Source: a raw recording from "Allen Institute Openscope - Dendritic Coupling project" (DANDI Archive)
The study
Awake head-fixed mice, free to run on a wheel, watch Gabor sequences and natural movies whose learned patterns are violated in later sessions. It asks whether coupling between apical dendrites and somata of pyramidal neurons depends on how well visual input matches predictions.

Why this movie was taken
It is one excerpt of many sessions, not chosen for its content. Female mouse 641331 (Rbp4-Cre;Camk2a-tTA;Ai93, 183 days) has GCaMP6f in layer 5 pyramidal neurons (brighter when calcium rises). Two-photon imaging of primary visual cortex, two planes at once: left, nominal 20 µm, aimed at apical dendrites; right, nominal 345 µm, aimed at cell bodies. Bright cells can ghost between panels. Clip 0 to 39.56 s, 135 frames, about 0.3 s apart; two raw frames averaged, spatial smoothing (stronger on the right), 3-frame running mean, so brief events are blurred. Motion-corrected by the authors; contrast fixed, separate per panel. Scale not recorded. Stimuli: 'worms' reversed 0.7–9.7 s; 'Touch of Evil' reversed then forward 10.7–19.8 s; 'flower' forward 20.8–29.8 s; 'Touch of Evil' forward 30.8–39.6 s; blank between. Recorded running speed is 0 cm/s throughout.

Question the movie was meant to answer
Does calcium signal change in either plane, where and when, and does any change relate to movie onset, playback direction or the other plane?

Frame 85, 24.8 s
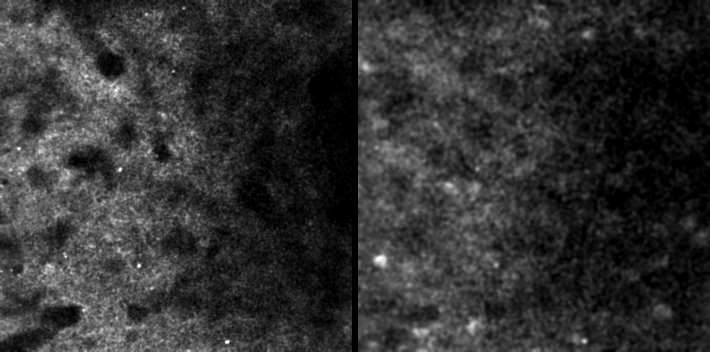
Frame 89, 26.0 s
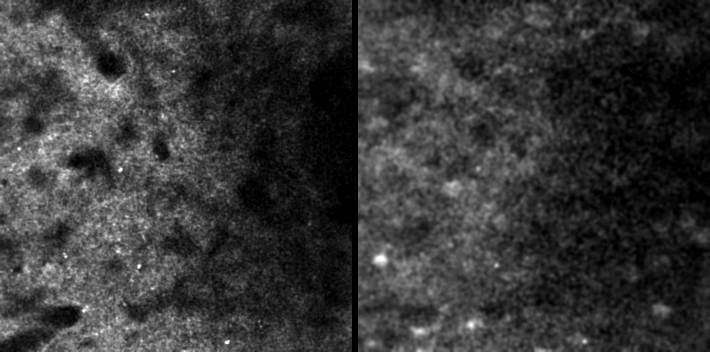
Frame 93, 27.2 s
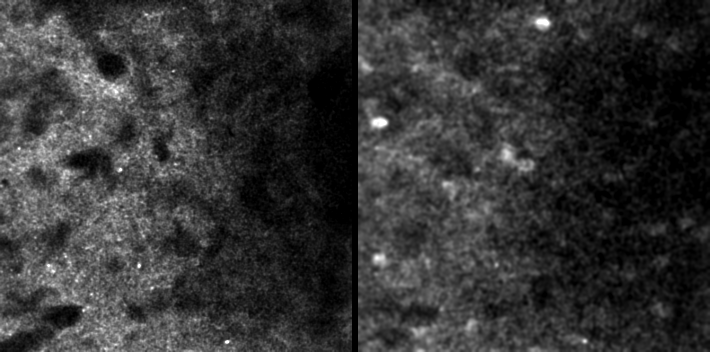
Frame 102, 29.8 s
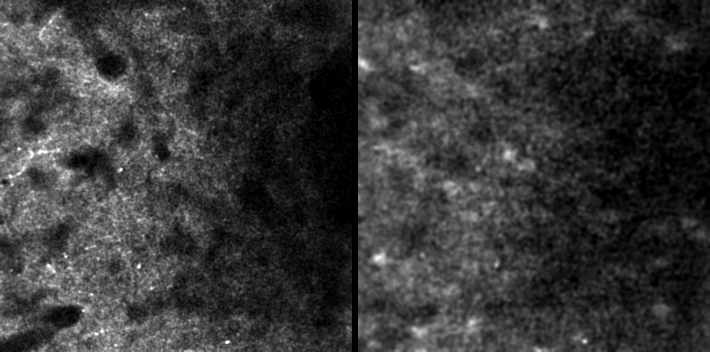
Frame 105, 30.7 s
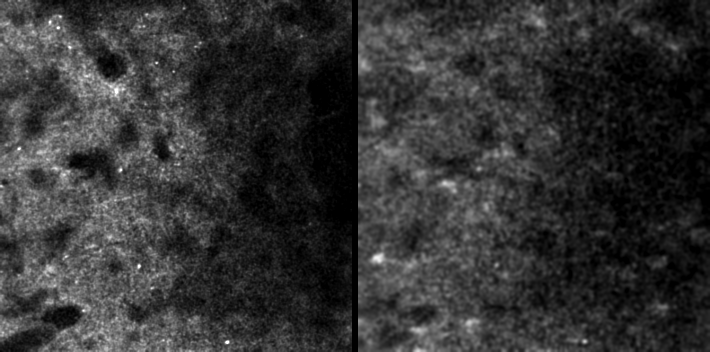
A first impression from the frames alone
A candidate soma-branch pair: lit together twice, apart once when the soma was brightest. At 22.4 s the side-edge soma is very bright while a short process on the same flank of the superficial plane is lit. At 29.2-29.8 s a profile at nearly the same deep edge position brightens again, and a long dendrite lights in nearly the same superficial place. At 36.0-36.3 s the soma is brighter than before, yet that dendrite is not clearly visible. If this is one neuron, its soma-to-tuft transfer would differ between events, which is the quantity the experiment is about. The notes treat these as unrelated events. Caveats: no trunk is visible, the 29.2-29.8 s deep profile is narrower and cut by the edge, a mid-field soma is also active at 29.8 s, and two coincidences can be chance. The pairing is inference; the separate brightenings are seen.

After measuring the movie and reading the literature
Soma-branch "decoupling" comes from mixing two structures
A cell body and a dendrite that seemed to light together twice and then come apart are not shown to be a repeating pair, because the second joint flash used a differently shaped dendrite and a different deep profile, although which branches belong to which cell remains untested.

A layer 5 cell body that lights a tuft branch on some occasions and not others would bear on this project's question. The first reader saw an edge soma and a flank dendrite bright together at 22 and 29-30 s, then the soma alone at 36 s. What cannot be tested comes first: no trunk is visible, there is no z-stack, and the clip holds only two soma events. No branch here can be assigned to a cell.

The brightenings are real, but only one of the two joint events involves this soma with the 22 s branch. The soma fires at 21.6-22.7 s and 36.0-37.8 s. At 22.1-22.7 s a short process, A, lights; at 29.5-30.4 s a longer one, B, lights beside it. Their outlines share 18 pixels of 161 and 278 and their patterns do not match (correlation -0.05). A is flat while B peaks, where 30% of A's own event would have been detected and 10% would not. Image shift in that plane is at most 0.1 pixel. The deep profile at 29.2 s is displaced by about 5-7 pixels across and 4-5 up from the soma at matched brightness, so it is probably another structure.

At 36 s B is absent, but B had no overall correlation with this soma (r -0.03). A does rise again, at about 45% of its earlier size (p 0.0007). The soma is not clearly brighter: both events saturate, and an unclipped flank reads 175 against 184.

Some measurements go against a clean separation. Part of B's place lights at 22.7-23.3 s as the soma decays, so A and that part of B could be one long process lit in succession; its match to B's main event is weak (0.25). A's return at 36 s barely beats a match at frame 90, when the soma is quiet, and the deep panel rises there too, unexplained.

A may belong to the soma: it rises at two of two soma events (r 0.47; 0.35 without the first). Yet 58% of frames contain an active deep cell, and another cell correlates similarly. For B, the mid-field soma fits better, also unproven.

Averaging blurs order and clipping hides peak size, but neither would turn one path into another. Two earlier sessions could not test the pair.

The record, as shown, reports no result. In V1 layer 5, about 40% of somatic events are not detected in the tuft (PMC6974354), so even the original reading would be a familiar kind. Nothing new is established beyond a caution about outlining branches event by event.

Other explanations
(1) A belongs to the edge soma: A rises at 2 of 2 soma events. For: r 0.47, p 0.008; without event 1, r 0.35, p 0.017; A lags one frame. Against: n=2, second rise faint with a near-equal pattern match at frame 90; cell (128,209) correlates similarly (r 0.49 v 0.45) though above threshold at only 1 of 2; 58% of frames contain an active deep cell and 3-4 are active at the A events. About 0.25.
(2) Chance coincidence or shared drive in a busy field explains soma-A timing. For: that base rate; cell (128,31) also fires at 36 s. Against: A's 36 s rise is its highest window outside event 1. About 0.65.
(3) Crosstalk produces A at 36 s. For: deep signal at A's place rises. Against: in raw units superficial about 52 v deep about 12, the reverse of a faint deep ghost; no shaped deep object there. About 0.1.
(4) Original reading, one neuron with changing transfer. For: B's place partly lights after the first soma event. Against: displaced deep profile at 29 s, different main path. About 0.07.
(5) Motion or focus: superficial shift at most 0.1 px; deep-panel estimates reach 1.0 px somewhere in the clip but at most 0.3 px at the listed event frames; axial motion untested. About 0.03.
Rivals 1-3 concern A at 36 s, 4-5 the claim; they are not one exclusive list.

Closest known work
PMC6974354 (opened in passages): soma, trunk and tuft of V1 layer 5 neurons in awake mice. Same-neuron tuft branches correlate highly (example 0.96 v 0.13 for another neuron); an estimated 39-40% of somatic events are not detected in the tuft, mostly smaller ones. Same: soma events with weak or absent tuft signal. Different: their compartments were assigned to one neuron; nothing is traced here. Left as new: nothing established; only an outlining caution for this clip. PMC10860604 (opened in passages): separate recordings, no paired coupling. PMC10192216 (abstract opening only): earlier dataset descriptor.

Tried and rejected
Drift as the cause of the A/B displacement (at most 0.1 px). Deep ghost as the source of A at 36 s (amplitudes wrong way round; residual deep rise unexplained). Low sensitivity as the reason for silence: both branches recoverable at 30% of their event, not at 10%. Edge-cut soma as the 29.2 s profile: displaced at matched brightness. Earlier sessions. B v mid-field soma only suggestive.
PROCESSING: the 3-frame running mean of 2-frame averages blurs onsets and makes neighbouring frames dependent, so the order within 22.1-23.3 s and the one-frame lag are approximate. Smoothing and fixed contrast clip the soma, so peak size cannot be compared. It would not redraw one path as another. The 40 s excerpt supplies only two soma events. P values are uncorrected, and mask A's p at 76-78 and mask B's at 101-103 are circular.

